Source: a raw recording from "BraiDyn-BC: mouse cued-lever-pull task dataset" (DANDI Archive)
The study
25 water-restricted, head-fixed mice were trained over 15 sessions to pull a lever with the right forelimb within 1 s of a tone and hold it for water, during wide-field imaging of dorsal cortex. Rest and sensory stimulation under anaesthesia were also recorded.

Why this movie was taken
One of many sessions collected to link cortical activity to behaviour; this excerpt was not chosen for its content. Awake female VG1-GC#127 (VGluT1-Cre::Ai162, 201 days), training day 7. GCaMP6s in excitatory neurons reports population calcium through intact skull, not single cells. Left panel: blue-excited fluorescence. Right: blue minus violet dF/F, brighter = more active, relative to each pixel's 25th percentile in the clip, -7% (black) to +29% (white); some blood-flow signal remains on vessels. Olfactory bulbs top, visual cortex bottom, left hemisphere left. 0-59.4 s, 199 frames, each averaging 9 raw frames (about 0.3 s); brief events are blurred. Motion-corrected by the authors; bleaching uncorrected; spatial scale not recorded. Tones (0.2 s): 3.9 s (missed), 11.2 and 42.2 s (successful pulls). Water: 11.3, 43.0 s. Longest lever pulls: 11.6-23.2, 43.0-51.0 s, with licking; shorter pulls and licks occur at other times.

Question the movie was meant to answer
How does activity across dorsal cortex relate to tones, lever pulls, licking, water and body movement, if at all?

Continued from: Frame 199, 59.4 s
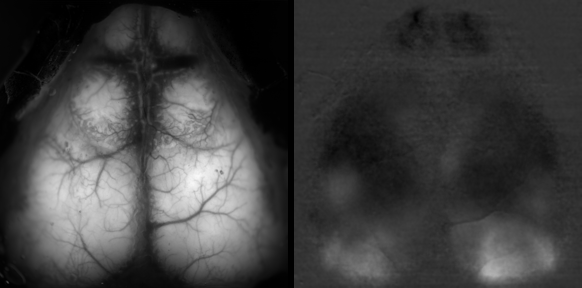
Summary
Excitatory neurons across dorsal cortex moved through changing regional states, mostly mirrored between hemispheres, as thalamic, callosal and arousal inputs would predict. GCaMP6s reports their pooled calcium, so fast firing is smoothed.

Most large changes follow behaviour. Uncued pulls with licking recruit cortex broadly (6.9-9.0, 26.8-29.0, 53.7-56.5 s), and still periods bring deep troughs (5.4, 30.6, 34.8-37.2, 40.8 s). In the two long holds the early frontal and anterolateral response fades, central somatosensory patches persist, and visual cortex rises about 4 s after the pull begins (15.9 and 47.1 s). Lateral and forelimb somatosensory cortex rise again just after release (23.7, 51.6 s).

Three one-frame bursts stand apart: frontal and lateral cortex at 2.1 and 42.6 s, and nearly all dorsal cortex at 37.5 s. The movie ends in stillness with visual cortex active while somatosensory cortex is quiet (59.4 s).

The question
Body movement is the clearest correlate. In 2 s averages, forelimb somatosensory activity follows the load sensor closely (correlation about 0.8), frontal cortex less (about 0.6) and visual cortex weakly (0.3-0.4); the forelimb relation holds in five other sessions (0.6-0.9). Pulls and licks engage frontal, forelimb and central somatosensory cortex whether or not a tone or water comes, so neither is necessary. Before the 11.2 s tone the mouse was already licking; at 42.6 s the burst followed the tone but preceded water.

Tones may briefly engage visual cortex: its two largest one-frame rises fall at the 42.2 and 3.9 s tones, with a small left-sided rise at 11.2 s. Tones in the other sessions show no consistent rise, so this is tentative.

The sagittal sinus brightens with licking (correlation 0.65, repeated in four of five other sessions) and switches within about 0.3-0.6 s, so it reports displaced venous blood or motion, not firing. Two overlapping rewarded trials, 0.3 s averaging and no whisker, face or pupil record prevent separating pull, lick, reward and arousal.

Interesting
1. The bursts at 2.1, 37.5 and 42.6 s rise about 20% in 0.3 s and are symmetric. Other sessions of this mouse contain similar bursts, some without licks or pulls, while three other mice show one between them. They could precede movement, or be interictal-like events known in some GCaMP6 lines (PMC5604087). Confidence is high for the pattern, low for the cause. Field potentials with full-rate imaging and face video would decide.

2. Visual cortex acts apart from somatosensory cortex: at two tones, at the same stage of both holds, and in bands around a dimmer core during stillness (59.4 s). Sound-evoked twitches (PMC9905016), arousal or vision could each contribute. Retinotopic mapping, pupil and face video, and recording in darkness would test this.

3. Olfactory bulb signal often departs from cortex: low before and around both rewarded pulls, at 37.5 s and in several troughs, but recovering before sustained lateral activity in both holds. The dips can begin before licking, so licking is not their only cause. Breathing or sniffing may change. Confidence is moderate for the pattern and low for the cause. Simultaneous respiration, lick and whisker recording would test it.

